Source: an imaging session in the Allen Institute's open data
# Strong gratings quiet most interneurons in the upper visual cortex of a mouse

One might expect inhibition in the cortex to grow with the strength of the input. In this patch of primary visual cortex, most inhibitory neurons did the reverse. They were busy while the mouse faced a plain grey screen or a barely visible pattern, and bold moving stripes turned them down. Four in five of 470 interneurons preferred weak contrast to strong. Only one in seven preferred strong contrast, and those cells responded fully only while the mouse ran.

The simple explanation would be that the few inhibit the many. The session argues against that being the whole story, because the many were suppressed just as deeply when the few responded only a quarter as much. It also revealed a set of cells whose activity climbed for half a minute after the mouse settled down.

## The circuit and the experiment

Cortical interneurons fall into a few families. Parvalbumin (PV) cells inhibit the bodies of excitatory neurons, and somatostatin (SST) cells inhibit their dendrites and other interneurons. VIP cells mainly inhibit SST cells. The Lamp5 and Sncg families are common near the surface. Most studies label one family at a time. This five-month-old male mouse carried the calcium indicator jGCaMP8s in inhibitory neurons generally, so the families could be watched together but not told apart. Every family name attached to a cell below is a guess.

Eight planes, each 400 µm wide, were imaged about 11 times a second for an hour. They lay 35 to 307 µm deep, roughly from layer 1 to the bottom of layer 2/3. The mouse belonged to a learning study, but on this day it had no task. It ran 48% of the time, typically near 50 cm/s.

The mouse saw 1,092 drifting gratings in eight directions, each shown for two seconds with a second of grey between. One 14-minute block varied contrast from 5% to 80% at a drift rate of 1 Hz. The next varied drift rate from 1 to 15 Hz at 80% contrast. Six minutes of grey followed, and then both blocks were repeated. The logged stimulus times ran 20 seconds ahead of the neural responses in all four blocks and were shifted to match. The contrast, rate and direction of each trial were inferred from numbered conditions, in an order that fits the responses.

Activity is given as the percentage by which a cell's fluorescence exceeds its own low baseline (ΔF/F), and differences are given in percentage points. Error bands and bars in the figures are standard errors across trials or pauses.

## 1. Four in five interneurons prefer weak contrast

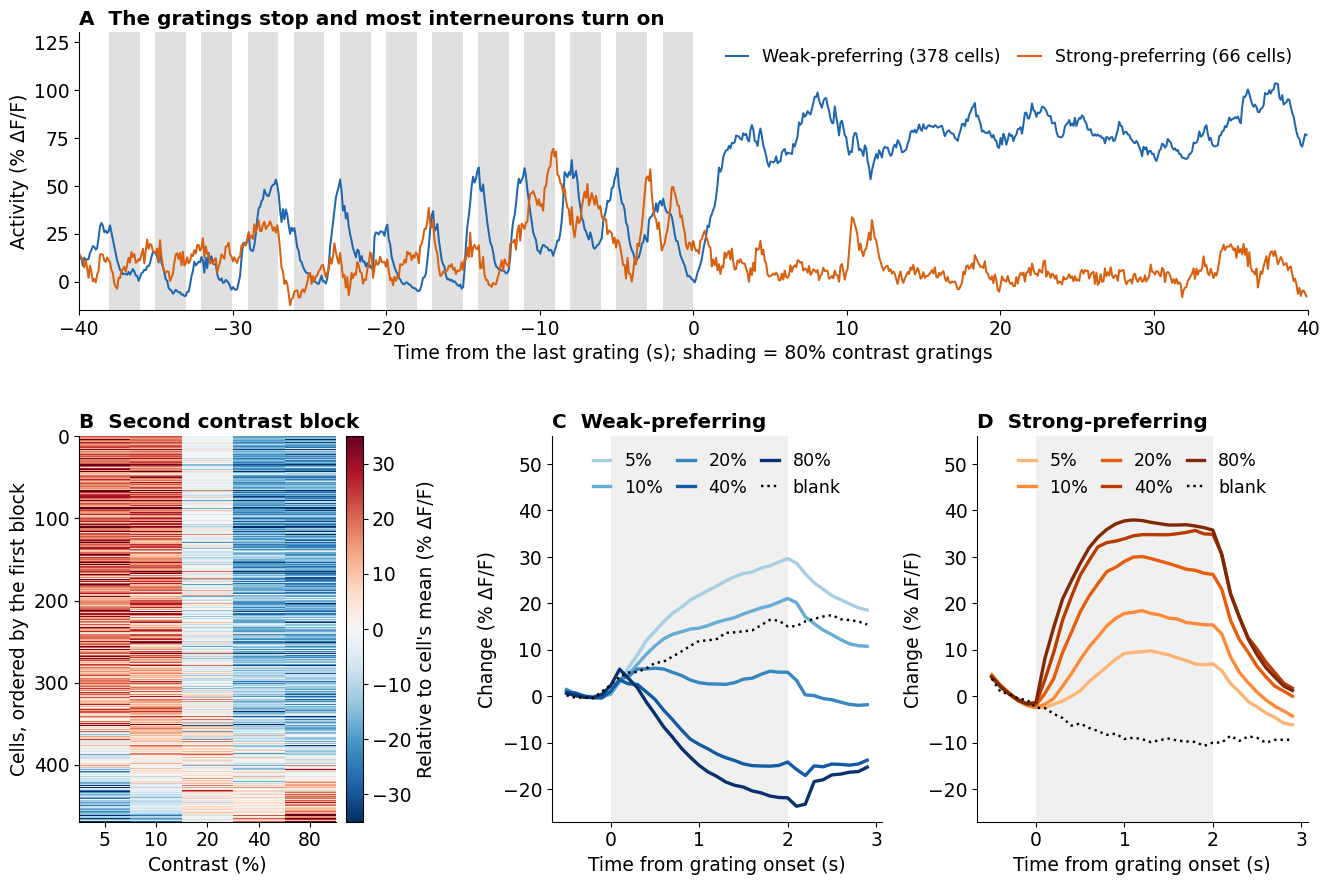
Of the 470 cells, 378 (80%) were significantly more active under 5–10% contrast than under 40–80%. I call them weak-preferring. Another 66 (14%) were strong-preferring. Shuffled trials never produced more than nine such cells in total.

The weak-preferring cells averaged 61% during the long grey period and the same under 5% contrast. They fell to 40% at 20% contrast and to 26% at 80%. When a block of strong gratings ended, they climbed within about three seconds to a high plateau (panel A). A strong grating gave them a small kick at onset, then began to pull them down after 0.2–0.3 s (panel C).

Both suppression and excitation contributed. Compared with the change over the 14 blank trials in the contrast blocks, 80% gratings lowered activity in 281 of all 470 cells and raised it in 91. Gratings of 5% contrast raised it in 204 and lowered it in 25. Between those two contrasts, the mean activity of the whole inhibitory population fell from 53% to 30%.

The preference was stable. Of 366 cells that preferred weak contrast in the first block, 365 leaned the same way 34 minutes later (panel B). It held during both running and stillness, and mean running speed did not differ between contrasts. The surrounding mesh of inhibitory fibres dimmed too, but the cell bodies lost about three times as much light, so contamination from that mesh cannot explain the effect. The exact share does depend on which cells are visible: it was 92% among the brighter cells and 71% among the dimmer ones.

VIP cells are known to respond to low contrast and to be suppressed by high contrast (Millman et al., 2020, eLife). But they make up only about a fifth of layer 2/3 interneurons (Mesik et al., 2015, Frontiers in Neural Circuits), and weak-preferring cells were the majority at every depth here. The behaviour therefore probably extends to other families, as reported for Lamp5 cells in layer 1 (Huang et al., 2024, Research Square preprint). Its breadth is unexpected, since a survey of molecularly identified interneurons found most families mainly excited by gratings, with only Sncg cells uniformly suppressed (Bugeon et al., 2022, Nature). That survey used half-second patches with finer stripes, which may recruit the circuit differently. Brevity alone is an unlikely explanation. Fluorescence here needed about 0.7 s to complete half its fall, but the firing estimated from it needed only about 0.2 s.

## 2. Running amplifies the visual response of the strong-preferring minority

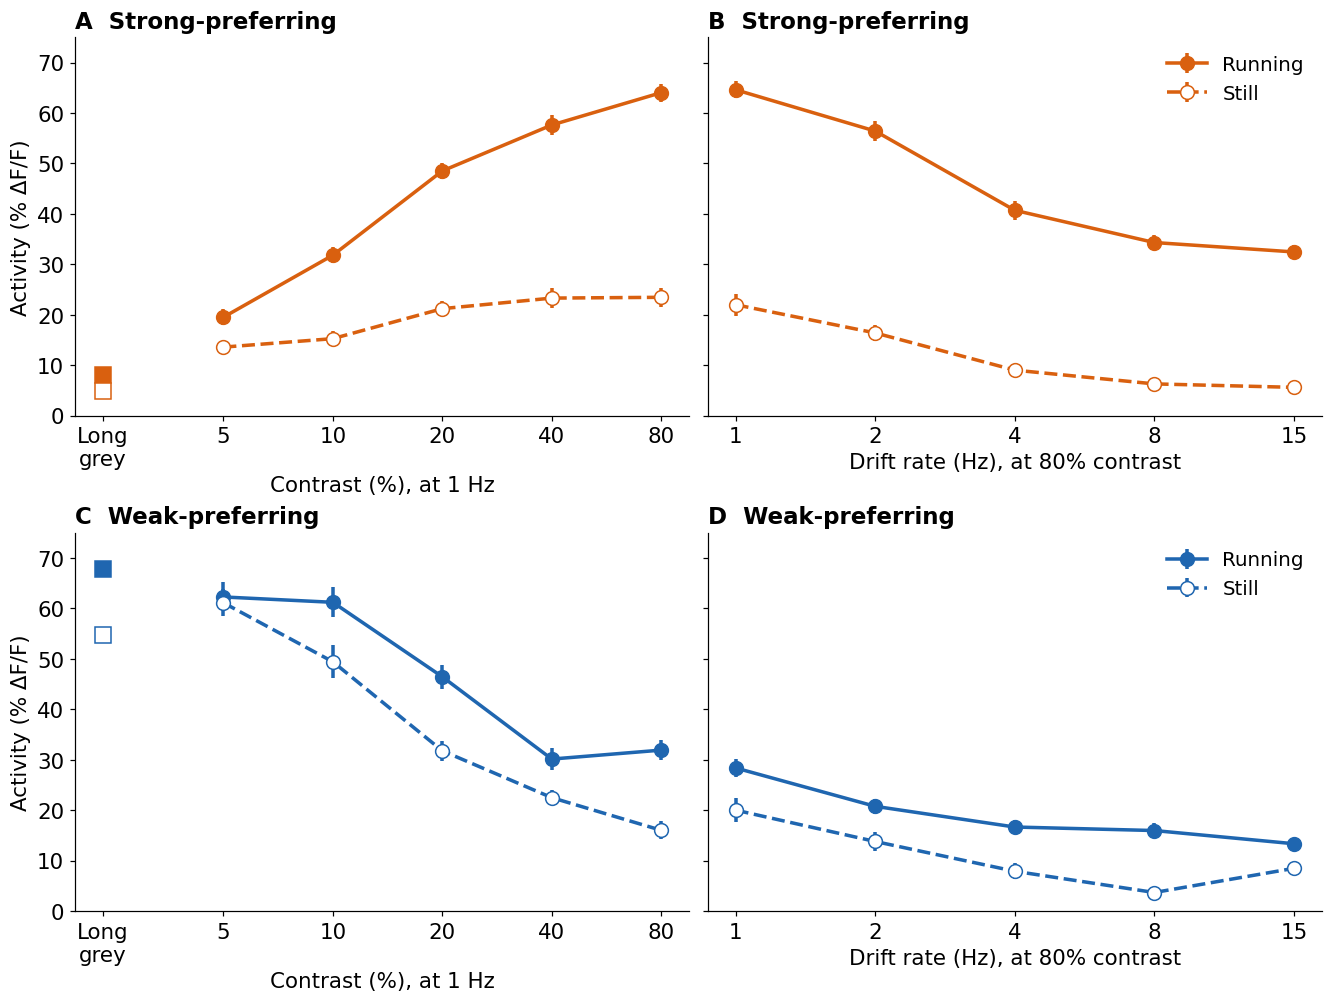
The 66 strong-preferring cells sat near their baseline on grey. Their response to contrast began within about 0.1 s and reached half its size by 0.2 s. They became more common with depth, from 7% of cells in the top two planes to 20% in the bottom two.

Running alone did little to them. On grey they averaged 5% when the mouse was still and 8% when it ran. Under a slow, 80% grating they averaged 23% when it was still and 64% when it ran (panel A). The difference had the same sign in 63 of the 66 cells and appeared in all four blocks. It was graded with speed, levelling off near 50 cm/s.

These cells also differed in the drift rates they could follow, probably along a continuum. During running, 41 of them responded well at 1 Hz, with a rise of 55 points, and only weakly at 8–15 Hz. The other 25 gave a rise of 35–41 points at every rate. Of those 25, 22 lay at 189 µm or deeper, against about half of the 41, although the overall trend with depth was not significant.

SST cells are known to prefer high contrast (Millman et al., 2020), and locomotion increases their responses to large stimuli (Dipoppa et al., 2018, Neuron). The slow-preferring cells fit that description. They probably pool input from many excitatory neurons whose visual responses grow during running, so that running has little to amplify on a blank screen. The cells that follow fast gratings might be PV cells or a second kind of SST cell.

## 3. The suppression does not track the minority

SST cells inhibit other interneurons, and the minority here turned on just before the majority turned off. If that inhibition were the main cause, the majority should be quietest when the minority is most active. Three observations say otherwise.

First, stillness removed most of the minority's response to contrast and left the suppression intact. During running, going from weak to strong contrast raised the minority by 35 points and lowered the majority by 31. During stillness it raised the minority by only 9 points, yet lowered the majority by 36 (panels A and C above).

Second, faster gratings lowered both groups together (panels B and D). From 1 to 15 Hz the minority fell from 50% to 21%, and the majority from 25% to 11%. In a still mouse watching an 8 Hz grating, the majority averaged 4%, against 55% on grey. The 41 slow-preferring cells had by then dropped below their own level on grey, so they can hardly have been the cause. The 25 cells that follow fast gratings remained active, at 19% against 7% on grey, and could contribute. But their activity barely changed with drift rate while the suppression deepened.

Third, across repeats of the same strong grating, a larger response in the minority did not go with deeper suppression. The correlation between the two groups' activity was 0.03 during running and 0.22 during stillness, where direct inhibition predicts a negative value. Shared input could mask such a link, so this is the weakest of the three arguments.

My guess is that the majority loses excitation. The visual cortex is known to operate as an inhibition-stabilised network, in which interneurons depend heavily on local excitatory cells (Sanzeni et al., 2020, eLife). Many layer 2/3 excitatory cells themselves prefer low contrast (Millman et al., 2020). If a large, strong grating quiets them, their inhibitory partners would follow. Inhibition from cells below the imaged volume is an equally live possibility. Neither excitatory cells nor deeper layers were recorded.

## 4. Fast gratings suppress more deeply but release sooner

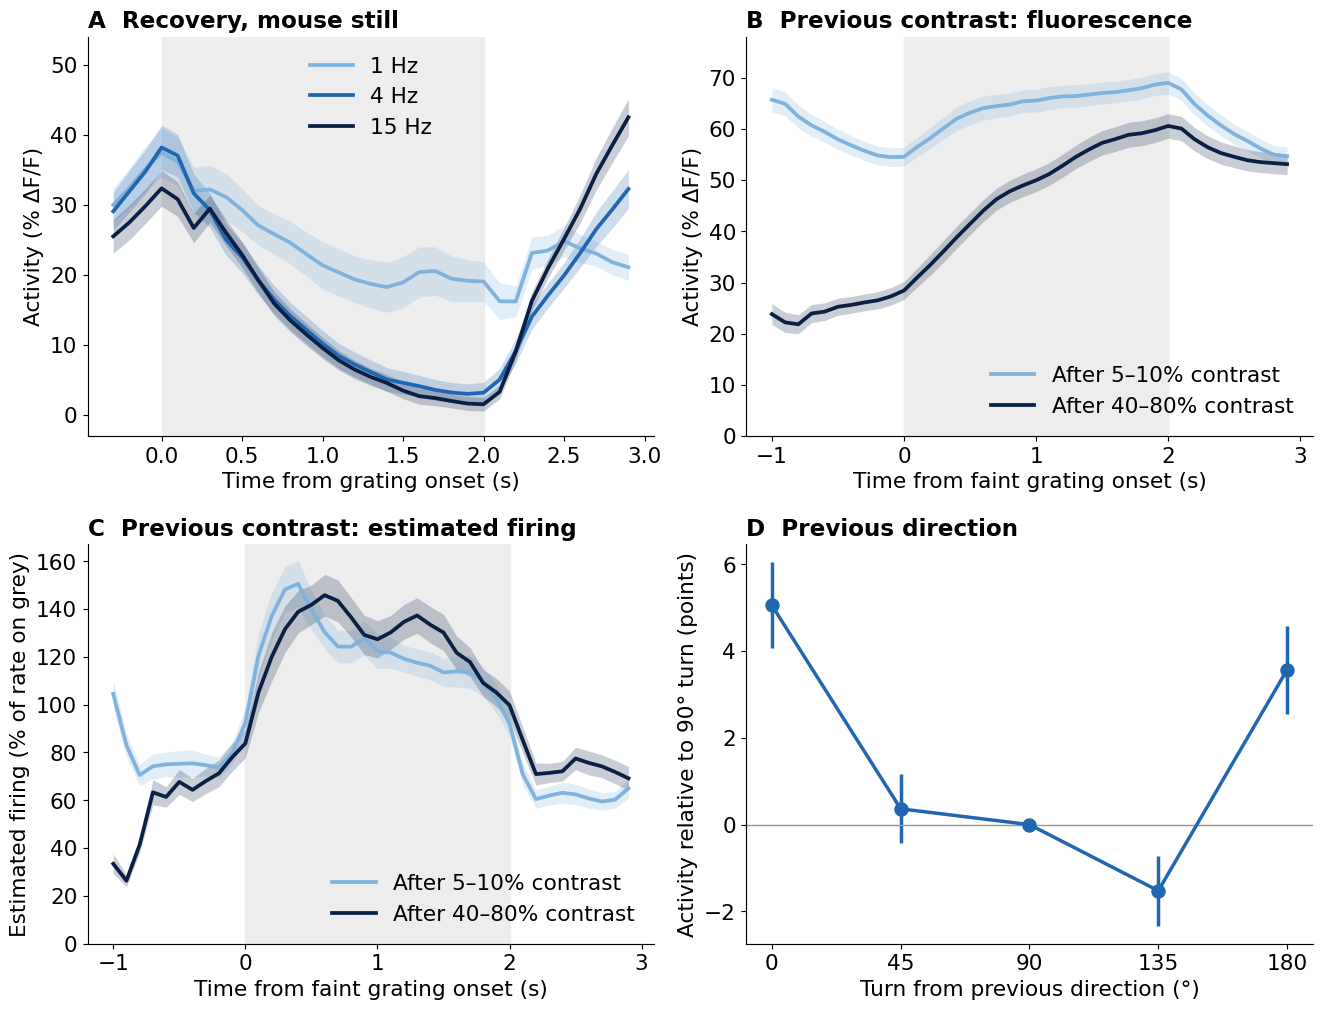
All four panels show the weak-preferring cells. Deeper suppression might be expected to take longer to wear off, but the order reversed once the grating disappeared (panel A). In a still mouse, these cells ended a 1 Hz grating at 20% and were at 21% some 0.6–0.9 s later. They ended a 15 Hz grating at 2% and reached 37% over the same interval. Of the 378 cells, 237 were significantly more active after the fastest grating than after the slowest.

During running the crossover was much weaker, with 29% after fast gratings against 24% after slow ones. The result in stillness rests on about 50 trials, most from the final block. The recovery was measured only until the next grating, when fluorescence had not yet reached its level on prolonged grey.

A sluggish indicator would preserve the order of the traces, so the crossing points to a real difference in the circuit. One guess is that slow gratings fatigue the excitatory inputs that sustain these cells on grey, while fast gratings hold those inputs down without tiring them. A rebound from hyperpolarisation could also contribute.

## 5. The suppression weakens when an orientation repeats

The previous grating's contrast left a mark on the fluorescence (panel B). The weak-preferring cells averaged 67% under a faint grating that followed another faint one, and 53% when it followed a strong one. This is probably lingering calcium rather than a memory in the circuit. The gap faded with a time constant of about two seconds whether the next grating was faint or strong. Firing, estimated by allowing for calcium decay, was no lower after a strong grating than after a faint one (panel C).

The effect of orientation cannot be explained that way (panel D). When a grating of at least 20% contrast repeated the previous direction, the cells were 5.0 points more active than after a 90° turn, on a mean of 19%. A reversal of direction, which keeps the stripes at the same angle, gave 3.5 points. Turns of 45° or 135° gave no such benefit. These differences allow for the activity just before the grating, and both appeared in each half of the session. The clearest evidence came from the drift-rate blocks.

Repetition thus made these interneurons more active, apparently by suppressing them less. The likely reason is that the suppression passes through orientation-selective neurons that adapt, and that care more about the angle of the stripes than the way they move. The strong-preferring cells did adapt during running, losing about 5 points on repeats as the majority gained 5. In a still mouse they showed no such loss, yet the majority gained 6 points, so the adapting cells probably include others that were not imaged.

## 6. Even the faintest gratings leave a stable signature of orientation and direction

The population carried detailed information about the stimulus. A readout trained on one contrast block identified which of eight directions was shown in the other on 53% of trials at 5% contrast, and on 87% at 80% contrast. Chance is 12.5%, and neither running speed nor activity before the faint gratings did better than shuffled trials. At 5% contrast the cells mainly signalled the angle of the stripes, and about half the errors named the opposite direction. The weak-preferring cells alone scored 50% and 71%, so they remained informative even while suppressed. Eye movements were not recorded and could contribute.

Direction tuning for strong gratings was very stable in the minority, with a median correlation of 0.91 between the two halves of the session. In the majority it was 0.56. Mismatched pairs of cells gave less than 0.2. Contrast changed the minority's tuning more than time did: their curves for faint gratings repeated well (0.66) but barely resembled their curves for strong ones (0.21).

Both groups favoured vertical and horizontal stripes over oblique ones, assuming the directions were numbered in the usual order. The minority did so by 13 points under strong gratings, and the majority by 8 points under faint ones. The strong bias for front-to-back motion reported in VIP cells (Millman et al., 2020) was not a consistent feature of this mixed population. The presumed front-to-back direction led at 5% contrast but not at 10%.

These interneurons probably inherit their tuning from the excitatory cells they pool. The change with contrast would follow if faint and strong gratings recruit different sets of those cells.

## 7. A subset builds up activity over half a minute of rest

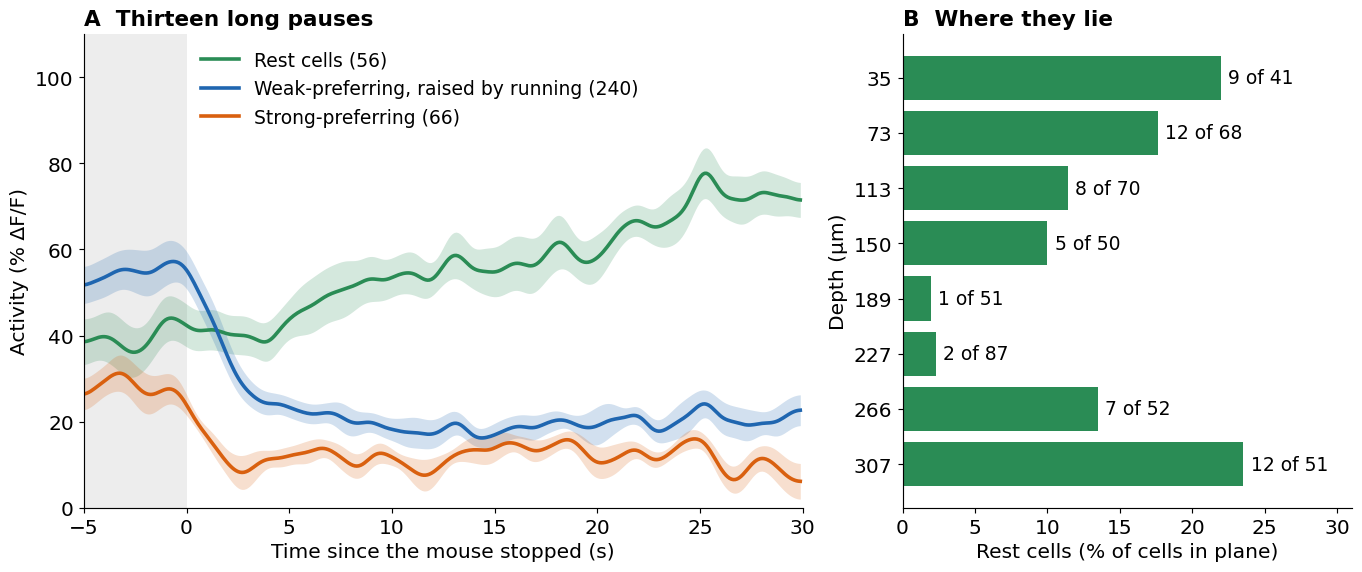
For matched contrast and drift rate, running raised activity in 315 cells (67%) and lowered it in 56 (12%). I call the latter rest cells, and 45 of them also belong to the weak-preferring group. A cell's relation to running was highly repeatable between the halves of the session, with a correlation of 0.92. It carried over only partly to the grey screen (0.46).

The two kinds of cell worked on different timescales. When the mouse stopped, the cells raised by running dropped within about three seconds and then stayed level. The rest cells hardly changed at first and then climbed, from 41% at 2–6 s after the stop to 70% at 20–30 s (panel A, which averages 13 pauses with mean stimulus responses removed). As a group they rose in nearly every pause longer than 30 seconds, and about half of them ramped reliably on their own. Cells picked from the first half of the session alone also rose in the later pauses. A mechanical shift of the brain should follow the movement itself and would be unlikely to produce so slow a ramp.

Rest cells lay in two bands (panel B). They made up 19% of cells at 35–73 µm, 2% at 189–227 µm and 18% at 266–307 µm. The deep ones were not optical copies of superficial cells imaged at the same moment, since their positions and fast fluctuations did not match. The superficial rest cells, down to 113 µm, ramped the most, from 42% to 87%. The deep ones rose from 33% to 44%.

Certain Lamp5, PV and SST subtypes are known to be most active in quiet, synchronised brain states (Bugeon et al., 2022). The upper band could be a subtype of Lamp5 neurogliaform cell and the lower band PV or SST cells. The ramp probably follows a gradual fall in arousal after movement ends. No pupil record was available, so that link is untested, and running cannot be separated from the arousal that accompanies it anywhere in this session.

## What this adds up to

In this one mouse, stimulus and behaviour determined which interneurons were active. A broad population was active on grey and under faint patterns. A small one took over when strong patterns coincided with running, and another grew during prolonged rest. Fast, strong gratings shown to a still mouse left the weak-preferring cells and most of the strong-preferring ones close to baseline, while a few dozen cells kept responding.

Calcium in cell bodies is an indirect measure of firing and does not show how much inhibition the target cells receive. Molecular identification of these cells would show whether PV cells are among the suppressed majority. Recording their excitatory neighbours would help show whether the majority is being inhibited or is losing its drive.

